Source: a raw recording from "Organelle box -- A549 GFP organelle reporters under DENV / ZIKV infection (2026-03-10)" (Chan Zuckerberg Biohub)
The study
Live human A549 lung adenocarcinoma cells, each well carrying one GFP-tagged organelle marker, were imaged in 3D every 6 h on a spinning-disk confocal in two uninfected wells, one Dengue-infected well and one Zika-infected well.

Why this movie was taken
It is one field of many in a collection comparing organelle markers with and without infection; nobody chose it for what it shows, so it may be uneventful. This is an uninfected control, well B2. Left: GFP-tagged H2BC21, a marker for chromatin, as a maximum projection that may not span the cells' whole depth. Right: label-free phase of the same field, one plane, reconstructed from brightfield. Both panels are grey; scale 0.353 µm per pixel, each panel about 211 µm wide. There are only 4 frames, at 0, 6, 12 and 18 h after the first, so cells can move, divide or detach unseen between frames. Fluorescence is shown with gamma 0.7 and fixed contrast; the brightest parts can saturate. Bleaching, drift and focus are not corrected. Fields of one well may overlap and are not independent replicates.

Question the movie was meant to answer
Without virus, what do the chromatin marker and the cells in phase look like over 18 h, and what, if anything, changes, as a baseline for the infected wells?

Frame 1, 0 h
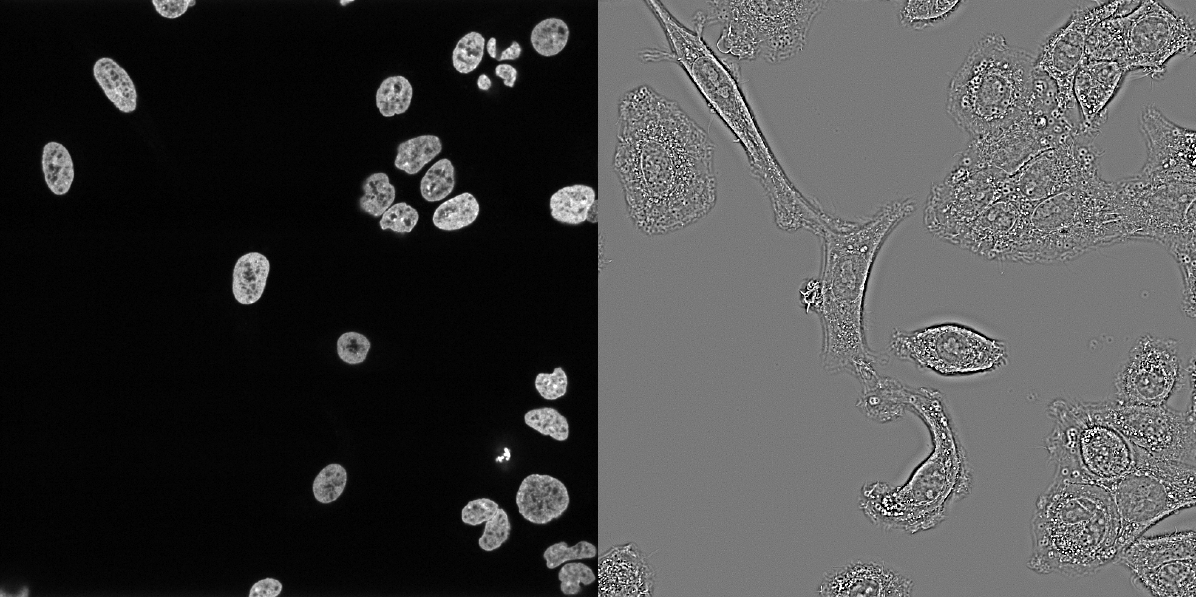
These are A549 lung adenocarcinoma cells, an epithelial line that forms islands but also migrates singly. GFP-tagged H2BC21 is a core histone H2B, so in nucleosomes it follows DNA packing: open chromatin is dim, heterochromatin brighter, nucleoli largely excluded, and mitotic or dying chromatin very bright. Phase adds cell spreading and contacts. This uninfected well asks how much nuclei and cells change over 18 h without Dengue or Zika virus.

The culture is sparse and mostly in interphase. Most nuclei are smooth ovals with fine chromatin texture, dark nucleolar gaps and some bright foci. Many cells adhere in two islands, while single cells are flat and well spread, stretched into a thin spindle or curved into a crescent, consistent with active adhesion and probably migration.

The baseline is already heterogeneous. One nucleus is unusually large (about 275 µm² against a median near 155 µm²), perhaps from higher ploidy or late cell cycle; others are lobed or notched, and one broad lower-island cell appears to hold two nuclei pressed together. In the upper island, four small chromatin bodies keep interphase-like texture and lie in two adjoining cells, two bodies on each side of a sharp cell border. They are probably sister cells with fragmented nuclei after a faulty mitosis, though apoptosis is possible. In the lower island, a very bright, irregular clump about 5 µm across coincides with a sharply outlined, rounded cell: it could be mitotic chromosomes only partly captured by the projection, or pyknotic chromatin.

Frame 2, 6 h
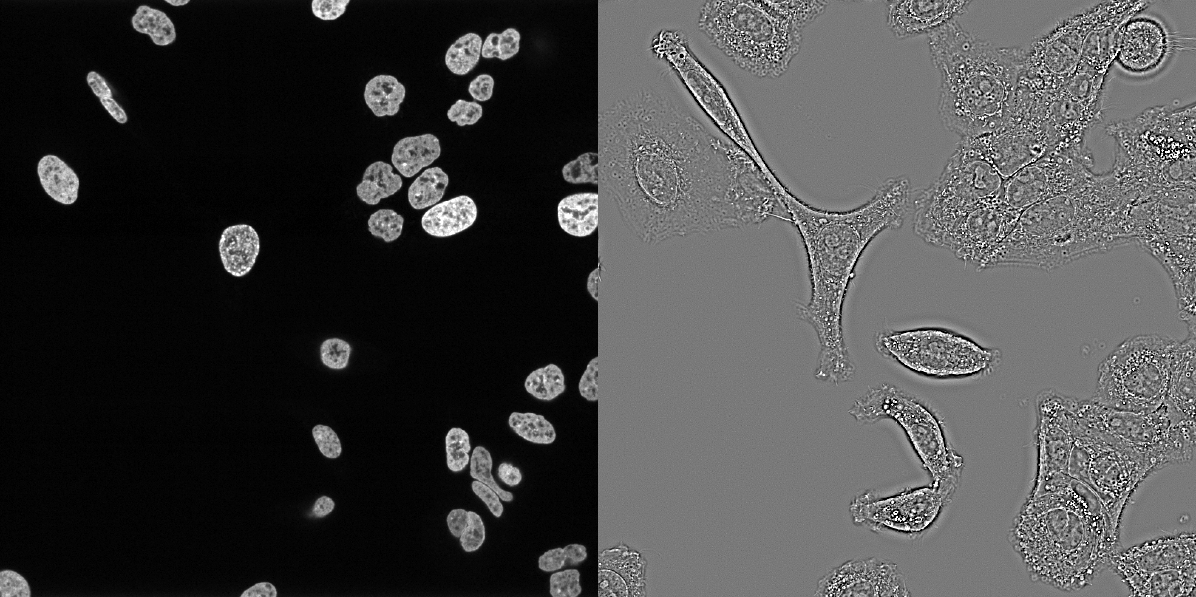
The uninfected culture is proliferating and remodelling. In the lower island, the bright clump and rounded cell have disappeared, as has the unusually large nucleus, and four additional interphase nuclei lie nearby: two as dim as the lost large nucleus and two brighter ones. That fits two divisions and favours mitosis over pyknosis for the clump, though exact parentage went unseen. The broad binucleate cell beside them keeps its two nuclei. The crescent cell's single nucleus has been replaced by two smaller ones in two cells joined at a narrow contact, probably daughters of a division.

The three-armed single cell is probably nearing mitosis: its H2B has gathered into coarse bright grains lining the nuclear rim, the most strongly granular nucleus in this frame, as expected in late G2 or early prophase.

The small chromatin bodies in the upper island have enlarged and kept interphase texture. In one cell they now form a single bilobed nucleus, in its neighbour two separate small nuclei. This weakens apoptosis and suggests daughter nuclei expanding after an abnormal mitosis. Beside them, a cell has rounded up on thin retraction fibres, with only a faint H2B glow; it is probably mitotic, its chromosomes lying outside the projected planes.

Meanwhile, the left-hand flat cell has spread a broad lamella, while the thin spindle cell has shortened and its nucleus is narrow and pinched, probably squeezed by the contracting cell body.

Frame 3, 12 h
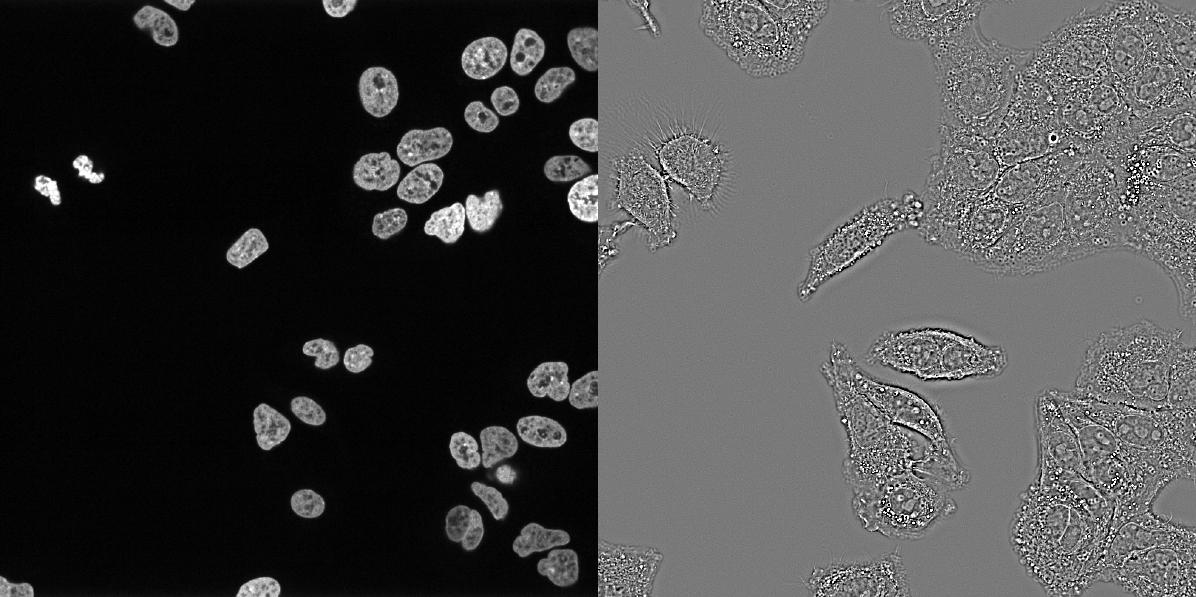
Division now dominates the baseline. The flat left-hand cell is in telophase or late cytokinesis: two small, very bright H2B masses, still condensed and each with a smaller side lobe, lie in two cells separated by a furrow. Radial retraction fibres around the daughters mark the mother's former footprint and probably guide their respreading; in other epithelial cells such fibres keep a memory of interphase shape (PMC7614879).

In the upper island, the brightest nucleus has been replaced by two similarly bright, notched ones, convincing daughters because both carry the mother's high H2B-GFP level. The compact, isolated spindle-shaped cell now holds two indented nuclei within one outline, so it is either newly divided or binucleate. The three-armed cell, whose chromatin was coarsening 6 h ago, has become a slimmer cell with a smaller nucleus, and another cell has appeared beside the crescent pair; division followed by separation is the likelier reading. The thin spindle cell could instead have moved there, but a thin process at the field's edge, near where that cell lay, suggests that it withdrew out of view.

The rounded cell has gone and two extra interphase nuclei lie nearby, both relatively dim as that cell's nucleus was at 0 h, fitting completed mitosis. The bilobed nucleus beside them has apparently become one smooth nucleus, consistent with post-mitotic re-expansion, while the neighbouring cell's two small nuclei have smoothed but stay separate.

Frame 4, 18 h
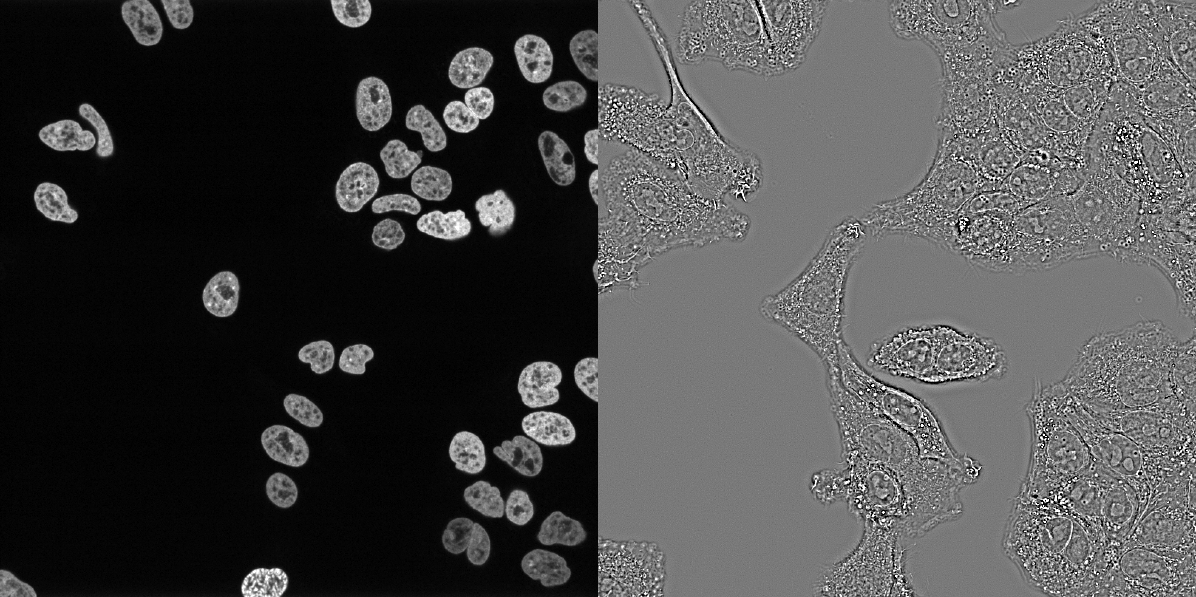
The telophase daughters have completed mitotic exit: their condensed H2B masses have more than doubled in area, from about 77 to 165–180 µm², and become interphase nuclei with nucleolar gaps, in flat, respread cells. Each keeps a small side lobe, as its telophase mass did, so irregular nuclear shape can be laid down as the nucleus re-forms. A third, elongated nucleus lies beside them in a cell trailing a long, taut tail out of the field, probably a migrant, perhaps the thin spindle cell returning, rather than another daughter.

The upper island's central cluster has gained two nuclei, probably through unseen division, though rearrangement is possible. Both brightest daughters keep their high H2B-GFP but remain notched, so irregular shape persists well into interphase. The isolated compact cell still holds two nuclei without a visible furrow, favouring binucleation over recent division; the broad lower-island cell also still has its two appressed nuclei. The slim cell that replaced the three-armed one has moved about 18 µm and now bridges the upper island and lower group, its nucleus rounder.

A nucleus at the lower edge has very probably entered prophase: its H2B has resolved into coarse, bright threads, the strongest such texture in the movie. No metaphase, anaphase or pyknotic figure is visible. The uninfected baseline therefore includes proliferation, migration and irregular nuclei, so these features alone cannot indicate infection.

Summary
H2B-GFP is built into nucleosomes, so it reports DNA packing, while phase shows the adhesions and contacts that let A549 cells spread, pull and migrate. At 0 h most cells are in interphase, apart from small chromatin bodies in two adjoining upper-island cells and one bright clump in a rounded cell. By 6 h the clump and an unusually large nucleus have gone and four interphase nuclei have been added, which favours mitosis. The crescent cell has apparently become two, another cell has rounded up, and the three-armed cell's chromatin has coarsened as in late G2 or early prophase. At 12 h the flat left-hand cell is in telophase or cytokinesis, its daughters ringed by retraction fibres. The brightest nucleus has been replaced by two bright ones, and the three-armed cell has probably divided. By 18 h the telophase chromatin has decondensed, its daughters have respread, and one lower-edge nucleus is very probably in prophase. Nuclei rise from roughly 30 to 45, counting those cut by the edge, through division plus some migration. Islands fill in, while single cells contract, extend and make new contacts.

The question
The movie answers this partly. Without virus, interphase chromatin stays finely textured with dark nucleolar gaps in all four frames, with no field-wide condensation or fragmentation. Median nuclear H2B-GFP falls only about 12%, but a few lower-island nuclei dim by a third to a half, probably from focus, flattening or bleaching, so local dimming is also part of the baseline. Cells stay attached and cover more of the field, from about 45 to 56%. The main changes are proliferation (inferred in every interval, caught directly in the 12 h telophase and its 18 h daughters), migration and spreading. Three other uninfected fields show nuclear counts rising about 1.4- to 1.7-fold, much like the 1.5-fold here. Notched, lobed, paired and very bright nuclei also occur, so none alone would indicate infection. No death is confirmed, but loss between frames could be missed. One small field, 6 h gaps and a projection that can miss chromosomes prevent rates, lineages or any infection effect from being established.

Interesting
1. The isolated compact cell has one nucleus at 0 and 6 h but two at 12 and 18 h, with no visible furrow, and a broad lower-island cell appears binucleate throughout. The compact cell probably failed cytokinesis; delayed abscission is possible. Moderate confidence. Membrane and midbody markers, imaged every 5–10 min, would test this, as would DNA content.

2. Four chromatin bodies at 0 h lie in two adjoining cells, probably sisters. In one, they apparently form a bilobed nucleus by 6 h and a single smooth one by 12 h; in the other, two small nuclei enlarge but remain separate to 18 h. After a faulty mitosis, fragments may join or stay apart, or the first nucleus may always have been continuous outside the projection. Low to moderate confidence, since identities went unseen. Rapid 3D imaging with lamin and centromere labels would separate these.

3. The brightest nucleus at 6 h gives two bright, notched nuclei at 12 h that stay bright and irregular at 18 h, and the telophase daughters keep the side lobes of their condensed masses. High H2B-GFP is probably inherited, and may reflect expression or ploidy; irregular shape may be set at mitotic exit, but whether H2B-GFP level affects it is unknown. High confidence in parentage, low in cause. DNA staining and sorted high- and low-GFP cells, compared with untagged cells, would test this.

